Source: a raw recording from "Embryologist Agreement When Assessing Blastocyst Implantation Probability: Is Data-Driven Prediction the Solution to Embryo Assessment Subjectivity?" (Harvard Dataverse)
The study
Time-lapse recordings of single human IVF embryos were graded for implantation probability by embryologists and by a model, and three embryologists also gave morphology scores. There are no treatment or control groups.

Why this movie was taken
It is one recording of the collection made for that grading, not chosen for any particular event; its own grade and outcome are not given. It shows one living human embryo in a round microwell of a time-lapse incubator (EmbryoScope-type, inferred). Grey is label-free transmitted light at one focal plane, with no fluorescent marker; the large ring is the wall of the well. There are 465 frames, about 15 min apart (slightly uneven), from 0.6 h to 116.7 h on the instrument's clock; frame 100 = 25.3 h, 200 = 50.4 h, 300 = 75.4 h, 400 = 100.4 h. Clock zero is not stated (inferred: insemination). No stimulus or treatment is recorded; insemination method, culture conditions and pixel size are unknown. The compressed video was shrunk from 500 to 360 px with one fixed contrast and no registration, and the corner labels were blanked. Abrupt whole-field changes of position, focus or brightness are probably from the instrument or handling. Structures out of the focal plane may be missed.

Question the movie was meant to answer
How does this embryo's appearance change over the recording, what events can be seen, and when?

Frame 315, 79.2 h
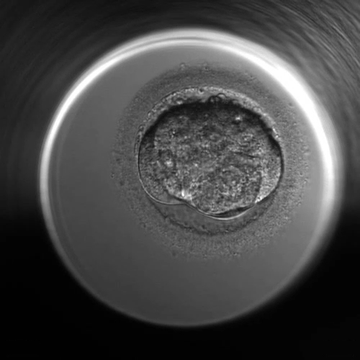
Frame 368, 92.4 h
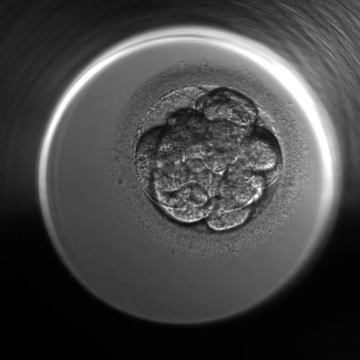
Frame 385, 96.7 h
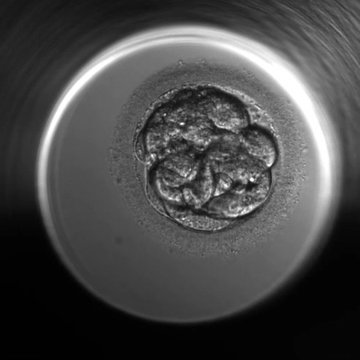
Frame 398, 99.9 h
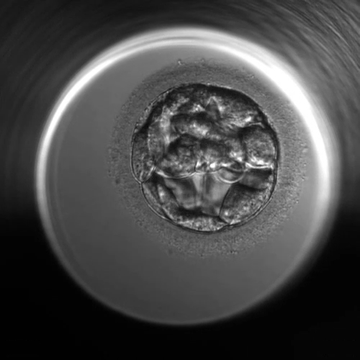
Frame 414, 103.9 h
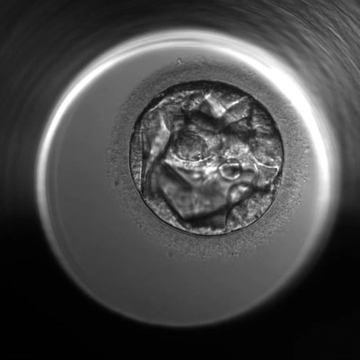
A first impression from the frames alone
The morula loosens into separate cells for about 15 h, then cavitates without visible recompaction. Frames: the compacted mass of 76-82 h loosens from about 82-83 h into ringed, separate cells at 92.4 h. Deep clefts remain at 96.7 h, yet a lasting wedge of fluid opens at about 97.5 h. Established knowledge: decompaction is common, and a blastocoel needs a sealed, polarised outer layer. Inference: sealing and polarity may be set up during the first compaction and survive the loosening, or be rebuilt within an hour or two by outer cells alone, so smooth compact form and epithelial competence may be separable.

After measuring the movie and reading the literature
Loosened human morula partly re-rounds, then fills with fluid
One human embryo that had packed into a smooth ball loosened into bulging cells for about ten hours, briefly opened small gaps that closed again, partly re-rounded, and then formed its cavity while still notched, a variant of a loosening that is common in clinical time-lapse.

Whether the outer cells stayed sealed or polarised during the loosening could not be tested: there is one focal plane and no marker. What follows is one embryo.

Before a human embryo hollows out, its cells flatten into a smooth ball, the morula. Outer cells then seal together and pump fluid inward. The first reader saw this embryo lose its smooth form for about 15 h and make a cavity without tightening again.

The loosening is real. At 77-82 h the embryo is smooth. Lobes deepen from about 85 h, and by 90-93 h single cells are outlined inside and bulge at the edge. Cell-boundary contrast falls from 0.184 before compaction to 0.134 when compact, then climbs to 0.190. The clear phase lasts nearer 10 h than 15 h.

The end differs from the first account. At 93.9-94.7 h dark gaps open between cells, and by 94.9 h they have mostly shut; focus and position are steady. Hand-traced outline solidity then goes from about 0.966 at 91-94 h to 0.98 at 95.4 h, against 0.995 when compact. Other measurements speak against calling this recompaction: boundary contrast never returns to the compact level and reaches 0.259, traced area grows from 13,640 to 15,404 px, so swelling may do the rounding, and deep notches remain at 96.4 h. The lasting cavity opens at about 97 h. Re-rounding is thus partial, and possible fluid pockets came before the lasting cavity. A single plane could hide or mimic the closing of gaps, though not easily the lobed outline.

None of three other embryos repeats the full sequence. Two cavitate while lobed with visible boundaries, VXVR_835 and briefly YRTF_361; FCKS_584 does so from a mostly smooth mass.

The record does not discuss compaction, and the source paper was not found. The nearest paper opened, PMC9883889, reports decompaction and recompaction in 168 of 281 human morulae, with blastulation starting at a mean of 95.1 h in fully compacting ones. In mice, weakly compacting myosin mutants still form a lumen, so some independence of compact shape and fluid is known.

The best account is ordinary decompaction, then partial re-rounding that overlaps with the first fluid. Sealing that survived the loosening is neither shown nor excluded. What is left as new is small: one described case of a cavity starting soon after deep notches. The searches reached only titles and abstracts in open literature.

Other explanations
1. Sealing and polarity laid down in the first compaction persist through loosening (the reader's reading), about 15%. For: cavity soon after notches; cells never lost all contact. Undecided: gaps shut and the outline re-rounds first, so sealing may equally be new; no junction or apical marker. Untested.
2. Full recompaction in other planes, about 5%. For: one plane only. Against: deep outline notches at f384 and interior contrast above the compact level.
3. Much of the late loosened look (93.9-97 h) is early fluid prising cells apart, not lost adhesion; about 35% as a contributor, not exclusive. For: gaps at f374-377, growing area, similar gaps in YRTF_361 from f326. Against: lobes at 86-93 h precede any clear gap.
4. Dividing cells rounding up (not exclusive, not scored). Established: dividing cells round; PMC9883889 associates 28.5% of decompacting embryos with further division.
5. Focus change, drift or splice: unlikely for f364-393 (steady zona sharpness, shift <=0.4 px).
6. Single-plane view: overlapping or rotating cells could alter visible boundaries and gaps; not excluded for the gaps' closing. Unlikely for the loosening itself, since outline lobes appear too.

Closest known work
Nearest: PMC9883889 (opened in part): human embryos in EmbryoScope, 5-7 focal planes. Decompaction is defined as independent blastomeres seen after compaction; 168 of 281 morulae (59.8%) decompacted and recompacted, including 66.4% of fully compacting ones, whose mean start of blastulation was 95.1 h (about 97 h here). Same: phenomenon and timing. Left over: the passages read do not describe cavity opening while still notched, nor an outline or contrast time course. That is a small descriptive addition from one embryo.
PMC8096435 (opened in part): mouse Myh9 mutants compact weakly yet form a lumen, and single-celled double mutants accumulate fluid in vacuoles. Differs: mouse mutants, not spontaneous decompaction; the partial independence of compaction and fluid accumulation is already known from it.
PMC8514238 (opened in part): polarization and compaction timing in human embryos; no loosened stage in the passages read.
PMC3315466 (opened in part): mouse E-cadherin chimeras that compact normally but fail to form trophectoderm, an uncoupling in the other direction.
PMC10158982 (opened in part): review citing decompaction and delayed blastocysts after gap-junction antibody.
PMC10772106, PMC13124717 (abstracts only, not opened): partial compaction in human time-lapse.
PMC6955590 (opened, no match for decompaction).

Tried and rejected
Automatic texture segmentation followed the zona and a misplaced circle; its curves were discarded. Automatic polar outline tracing was noisy and lost the left lobe at f372-378, so hand traces replaced it; its values after f378 are reported but not relied on. The boundary-contrast index cannot separate lost adhesion from fluid, so it was not used alone. Searches for cavitation from a decompacted human morula found no direct report.

